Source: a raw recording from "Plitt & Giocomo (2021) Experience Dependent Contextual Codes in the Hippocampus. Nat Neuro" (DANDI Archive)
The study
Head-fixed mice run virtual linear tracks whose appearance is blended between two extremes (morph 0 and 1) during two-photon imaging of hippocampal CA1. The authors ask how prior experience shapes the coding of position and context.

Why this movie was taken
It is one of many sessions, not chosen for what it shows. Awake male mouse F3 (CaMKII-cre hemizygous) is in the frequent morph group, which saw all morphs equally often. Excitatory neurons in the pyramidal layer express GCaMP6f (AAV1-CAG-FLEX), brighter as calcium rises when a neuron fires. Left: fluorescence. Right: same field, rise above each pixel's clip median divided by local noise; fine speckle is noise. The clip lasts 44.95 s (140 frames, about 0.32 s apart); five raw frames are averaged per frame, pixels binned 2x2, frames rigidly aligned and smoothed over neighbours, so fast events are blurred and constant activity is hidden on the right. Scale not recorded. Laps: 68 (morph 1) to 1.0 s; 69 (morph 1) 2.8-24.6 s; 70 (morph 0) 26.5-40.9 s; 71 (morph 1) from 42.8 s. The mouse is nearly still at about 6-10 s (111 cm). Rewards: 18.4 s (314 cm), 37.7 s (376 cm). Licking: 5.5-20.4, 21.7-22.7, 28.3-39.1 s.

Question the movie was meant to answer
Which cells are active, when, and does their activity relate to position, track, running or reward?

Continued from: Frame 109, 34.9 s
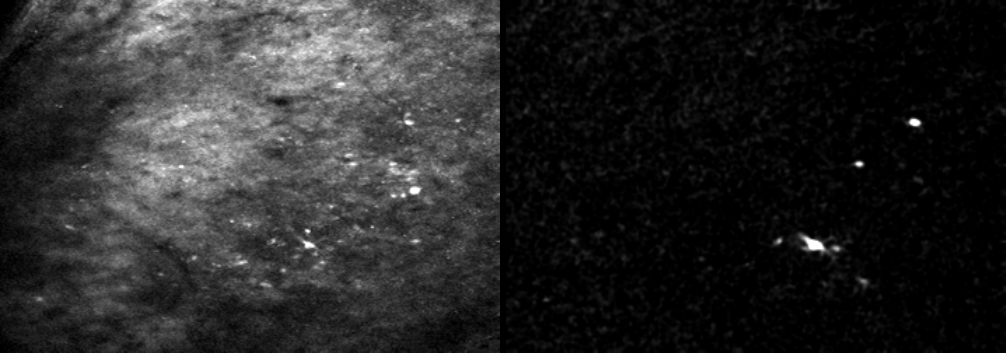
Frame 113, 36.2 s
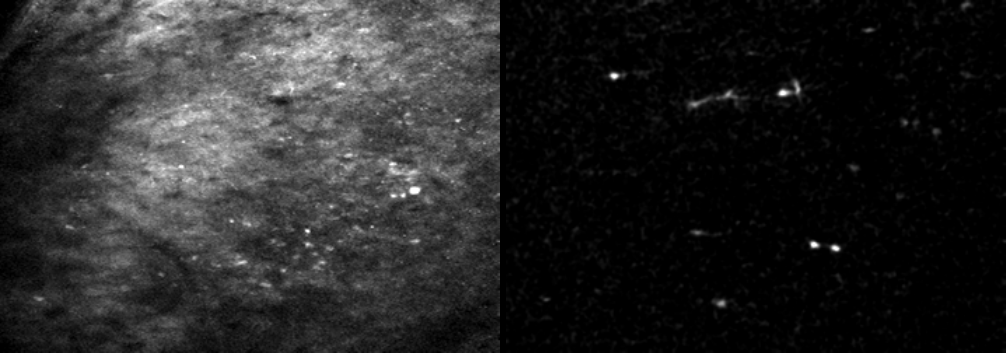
CA1 hands lap 70 from the strongly firing neuron to a scattered new group as the mouse nears reward. That neuron loses its processes between 35.2 and 35.6 s while its soma fades slowly, still visible at 36.2 s. The compact source beside it keeps its signal and even strengthens, so it is more likely a neighbouring cell with its own firing than a dendrite, which should have dimmed with the other processes.

One distant cell starts at 35.2 s, peaks at 35.6-35.9 s and is faint by 36.2 s. From 35.6 s another cell and a branched process brighten; the process is probably an in-plane dendrite with its soma out of view. A cell with a forked extension appears abruptly at 36.2 s. Because the branched process leads it by about 0.6 s, they probably belong to different neurons, though a local dendritic spike could come first.

The elongated source that stayed on around lap 69's reward also fires here, moderately, at 35.6-35.9 s, as the mouse runs through about 315-325 cm. That is close to the 314 cm where it fired before, but now without reward or a stop, so position explains it better than consumption; lap 69's other reward-zone cells stay faint or silent.

Licking is continuous and reward is 1.5 s away, so neither licking onset nor reward delivery triggers these staggered starts. Successive place fields fit; slowing or anticipation remain possible.

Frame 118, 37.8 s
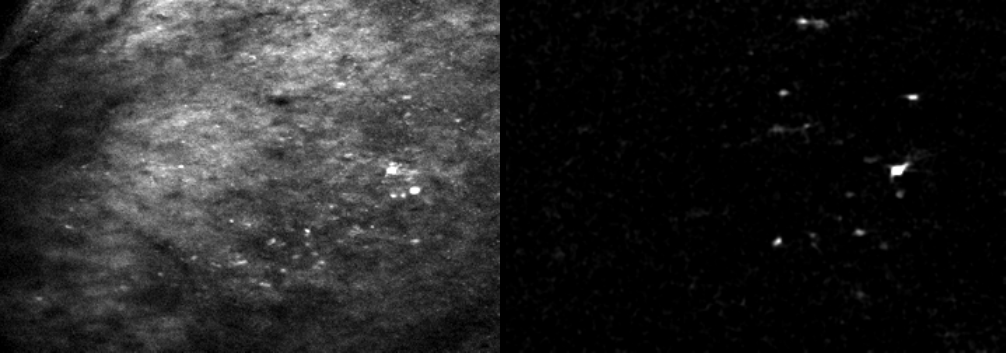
CA1 replaces the pre-reward group over about a second, then one pyramidal neuron fires very strongly around reward delivery at 37.7 s. The cell with the forked extension peaks at 36.5-36.9 s; its process is nearly lost by 37.2-37.5 s while its soma fades until 37.8 s. The neighbouring branched process has gone by 36.9 s, with that soma still near peak, which strengthens the reading that they are different neurons.

Two other cells are strong by 36.9 s, as the compact neighbour of the earlier strong neuron fades; one is nearly gone by 37.8 s and the other weakens. The slower of the two is not new: a source in exactly that place also fired near 60-100 cm and 285-300 cm on this lap, and at 195-240 cm in lap 69. If it is one cell, it has several fields or follows something other than position.

The dominant neuron is faint at 37.2 s, strong by 37.5 s and stronger at 37.8 s, also in raw fluorescence, with a short process that is probably a proximal dendrite. Its rise appears to precede reward, favouring position, anticipation or slowing, although temporal blurring makes so narrow a lead uncertain. Another cell becomes strong only at 37.8 s, so a reward contribution there remains possible.

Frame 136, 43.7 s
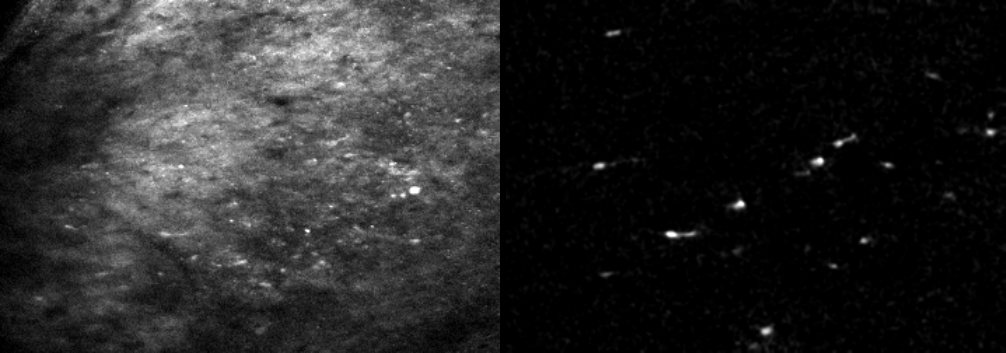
CA1 again fires for a prolonged time around reward, as in lap 69 but with different cells, then passes activity across the lap change. The dominant neuron loses its processes by 38.5-38.8 s but regains them by 39.5-39.8 s, while its soma stays bright. Decay cannot do that, so it probably fired a second burst that again invaded its dendrites, during consumption or just after licking ended at 39.1 s. A distant cell stays bright throughout and an elongated source strengthens by 39.5-39.8 s; both are nearly gone by 40.7 s. None of these was among the cells sustained around lap 69's reward, so reward alone does not select them. Position or morph could, and in other work moving the reward itself makes CA1 cells shift, appear or vanish (PMC12229899).

Another neuron fires strongly with its processes by 40.4-40.7 s, near the lap's end, and keeps only its soma signal at 41.7 s. None of the six cells shared by the ends of laps 68 and 69 returns here, although the mouse again runs fast. A different late-lap map on morph 0 would explain that, as could the later reward.

A further cell starts at 42.0 s, dominates at 42.7 s, just before lap 71, and is faint at 43.7 s, when about fourteen scattered sources are active. Three of them, including the distant cell that opened lap 69, were active at about the same place in that lap, also morph 1. The rest were not, at a similar speed and distance, so neither accounts for the larger ensemble.

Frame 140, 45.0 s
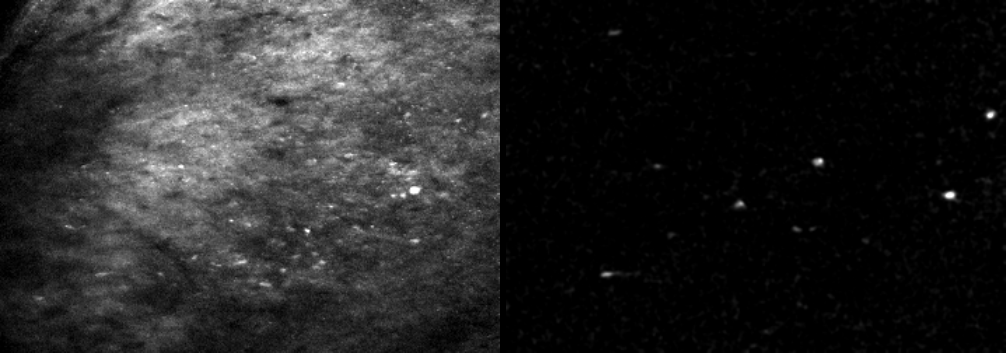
CA1 thins the broad group recruited early in lap 71 to a few cells while adding others, so the movie ends in the sparse, shifting state it began in. About half the sources active at 43.7 s, including one with a bright process, are nearly gone by 44.3 s. An elongated source follows by 44.6 s, while a central neuron and another cell stay strong to 44.3 s and then decay. These unequal declines argue against one shared movement or focus artefact.

One newcomer is strong by 44.0 s and another by 44.3 s. The first loses its faint processes by 44.6 s while its soma stays bright, again fitting faster dendritic clearance. The weaker source with a side process that strengthens by 44.6 s is the distant cell that opened both this lap and lap 69, now in a second bout further along the track.

Licking and reward are absent here, so neither drives this turnover; successive place fields or running remain plausible. The central cell is not the one that dominated early in lap 69, which stays silent. Only a minority of early cells are therefore shared by these two morph 1 laps, so the position code is repeated partially at best over this stretch, and single laps cannot say how much of the difference is ordinary variability.

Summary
CA1 pyramidal neurons receive CA3 and entorhinal input, while unlabelled interneurons restrain them. Spikes admit calcium that GCaMP6f reports for about a second. Activity here stayed sparse, with changing small groups replacing one another within about 1-2 s.

One group faded as lap 68 ended (0-1.0 s). Others followed early in lap 69, firing nearly vanished during the stop (6.5-8.4 s), and cells returned one after another from 9.4 s. Staggered groups followed to 15.5 s, then a lull near 16.2 s. Some cells fired for 2-3 s around reward at 18.4 s, and a strong late-lap ensemble peaked at 23.6-23.9 s, repeating much of the group seen at the end of lap 68. Lap 70 ran a relay of mostly different cells, with one neuron very strong around reward at 37.7 s. About fourteen sources were active early in lap 71 (43.7 s), fewer by 45.0 s.

The unequal timing of rises and falls argues against a shared movement artefact. Successive place fields are the likeliest explanation for many cells, though not for all.

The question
The movie answers it partly. It shows clearly when cells are active, and that licking alone cannot select them, since ensembles turn over during continuous licking (12.3-14.9 s, 30.7-36.2 s). Running alone does not set the level either. CA1 is almost silent during the stop at 111 cm, but strongly active while the mouse stands at 314 cm around reward, and it has a lull near 16.2 s at 26-29 cm/s.

Position on a given track gains its best support at the lap ends. Six sources active as lap 68 ends (0-1.9 s) return in the same places, in a similar order and at a similar delay as lap 69 ends (23.3-25.2 s). The population patterns over the last 50 cm correlate at about 0.6. None of the six returns at the end of lap 70, on morph 0, where the correlation is near zero. This is what track-specific maps predict, but it is one lap, with a later reward. In a companion recording of another mouse, same-morph laps also resembled each other (0.3-0.4) far more than laps across morphs (about 0.05), with reward at nearly the same place. In other mice, laps matched weakly even within a morph, so such repeats are not guaranteed. Here too, only about three sources recur between the starts of laps 69 and 71.

Reward delivery cannot start the cells rising by 17.8 s, but may prolong their firing. Different cells fire around the two rewards, so reward alone does not choose them. One cell sustained at 314 cm in lap 69 fires again near 315-325 cm in lap 70 without reward, which favours position, although it also fired near 120 cm. Moving a reward can itself change CA1 firing (PMC12229899), so track and reward place are not fully separated.

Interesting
1. Processes disappear before their somata (24.3, 35.6, 37.5 s). This is not just a dim signal sinking into noise: relative to its own peak, the forked process is at about 15% at 37.5 s when its soma is at about 58%, and two other cells behave alike. Thin dendrites probably clear calcium faster, though saturation of the indicator in the soma could slow its apparent decay. Faster, unsmoothed recordings with a dimmer or lower-affinity indicator would test it.

2. Some neurons fire in separate bouts. One fades by 33.0 s and returns at 33.6 s; another regains its processes at 39.5 s; and one source fires at 14.2-15.8, 27.8-28.8, 34.3-35.2 and 36.9-38.2 s, at different positions. Repeated bursts are likely, which a single place field cannot explain for the last. Several fields, reward-linked firing, or a second overlapping cell are possible. Plotting each cell by position over many laps, and shifting reward independently, would separate these.

3. Adjacent sources fire at different times (27.2-27.5 s, 32.0 s), suggesting that neighbours receive different effective input. I am fairly confident of the timing, less that each source is a separate cell. Segmentation with a structural label, then comparing tuning with distance, would test it.

